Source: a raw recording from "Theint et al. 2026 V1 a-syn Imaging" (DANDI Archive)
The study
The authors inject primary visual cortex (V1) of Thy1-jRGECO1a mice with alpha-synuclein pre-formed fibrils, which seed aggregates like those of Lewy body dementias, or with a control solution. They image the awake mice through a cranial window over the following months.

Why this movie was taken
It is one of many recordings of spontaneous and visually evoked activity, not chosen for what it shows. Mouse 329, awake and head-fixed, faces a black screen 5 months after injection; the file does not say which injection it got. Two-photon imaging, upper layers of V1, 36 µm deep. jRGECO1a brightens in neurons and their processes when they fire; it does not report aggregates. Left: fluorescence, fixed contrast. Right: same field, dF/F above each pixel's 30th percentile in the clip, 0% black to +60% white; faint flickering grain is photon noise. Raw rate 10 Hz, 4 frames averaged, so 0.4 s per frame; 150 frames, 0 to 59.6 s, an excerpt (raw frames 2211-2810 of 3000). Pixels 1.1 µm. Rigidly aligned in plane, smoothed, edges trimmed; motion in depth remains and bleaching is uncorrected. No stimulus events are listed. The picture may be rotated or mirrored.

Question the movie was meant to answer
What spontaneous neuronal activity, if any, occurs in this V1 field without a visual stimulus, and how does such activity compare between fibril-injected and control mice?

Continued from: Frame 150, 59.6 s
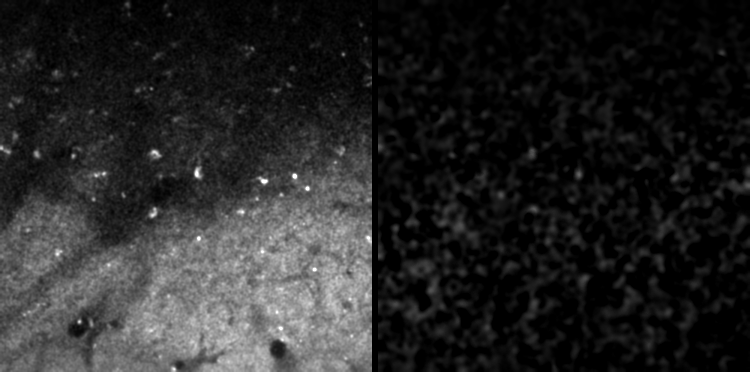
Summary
In layer 1 of V1, tuft dendrites of deeper pyramidal cells meet long-range and local axons. When these processes fire, calcium enters and jRGECO1a brightens; in Thy1-jRGECO1a visual cortex it then halves in only 0.11-0.18 s (PMC6181368), so lifts lasting seconds need continued input or a change of focus. Here the labelled neuropil stays near resting calcium for most of the minute. Its largest event begins at 35.6 s, when it rises from about 3% to 14% above rest in one 0.4 s frame, stays 7% or more above rest through 37.2 s and falls in one frame. A shorter lift of about 7% comes at 8.0 s. Vessels, puncta and stable bright objects do not change detectably at either, so shared calcium is the likelier cause. Lifts at 3.6, 16.8-18.8 and 55.2-58.4 s coincide with real changes in depth and are ambiguous; those at 27.6 and 33.6 s are weak and no more confined to labelled tissue than haze would be. Two small sites nearly 80 µm apart brighten repeatedly, one of them at about 0, 8, 24, 28, 34, 36-39, 45-47 and 52 s. No cell bodies are clearly resolved.

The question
The movie answers the first part partly and the comparison not at all. Spontaneous activity without a visual stimulus is probably present: a shared neuropil episode at 35.6-37.2 s, a brief one at 8.0 s, and one-frame flashes at local sites, for example at 34.4 and 52.4 s. It is sparse and small, and movements too slight to see in the anatomy cannot be excluded. The same field viewed with gratings shows rises of up to about 13%, with a weak 4 s rhythm matching the stimulus cycle, so this plane can report shared activity of this size. Quiet frames such as 28.8, 48.8 and 59.6 s show no coordinated rise, but summed neuropil can hide single processes, so the neurons need not be silent. One mouse with unknown injection and no known control cannot show any effect of fibrils.

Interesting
1. Depth shifts and neuropil lifts separate in time. The largest structural change, at 21-22 s, falls when the neuropil is quiet, while the largest lift, at 35.6 s, comes with none. Yet the plane reached at about 18-20 and 55-58 s raises the neuropil both times. My confidence that 35.6 s is calcium is moderate. A calcium-insensitive reference fluorophore to track depth, with pupil, whisking and locomotion, would test it.

2. One recurring site is an arc about 13 µm long around a dark hollow, with a constant punctum at its tip. It could be the rim of a small labelled cell body or a curved process. Its one-frame flashes suit firing, but its slow changes follow focus, and it dims whenever the plane shifts. I am moderately unsure. Fast volumetric imaging with sparse labelling could follow it in depth and find its parent neuron.

3. Crescent-shaped or rounded bright objects persist beyond the border, and bright puncta sit against a round, probably vascular profile. They could be meningeal or perivascular macrophages holding autofluorescent material. This is a guess, but border-associated macrophages mediate neuroinflammation in another alpha-synuclein mouse model (PMC10293214). Spectral imaging, then CD206 staining with a phospho-synuclein co-stain, would test it in both groups.

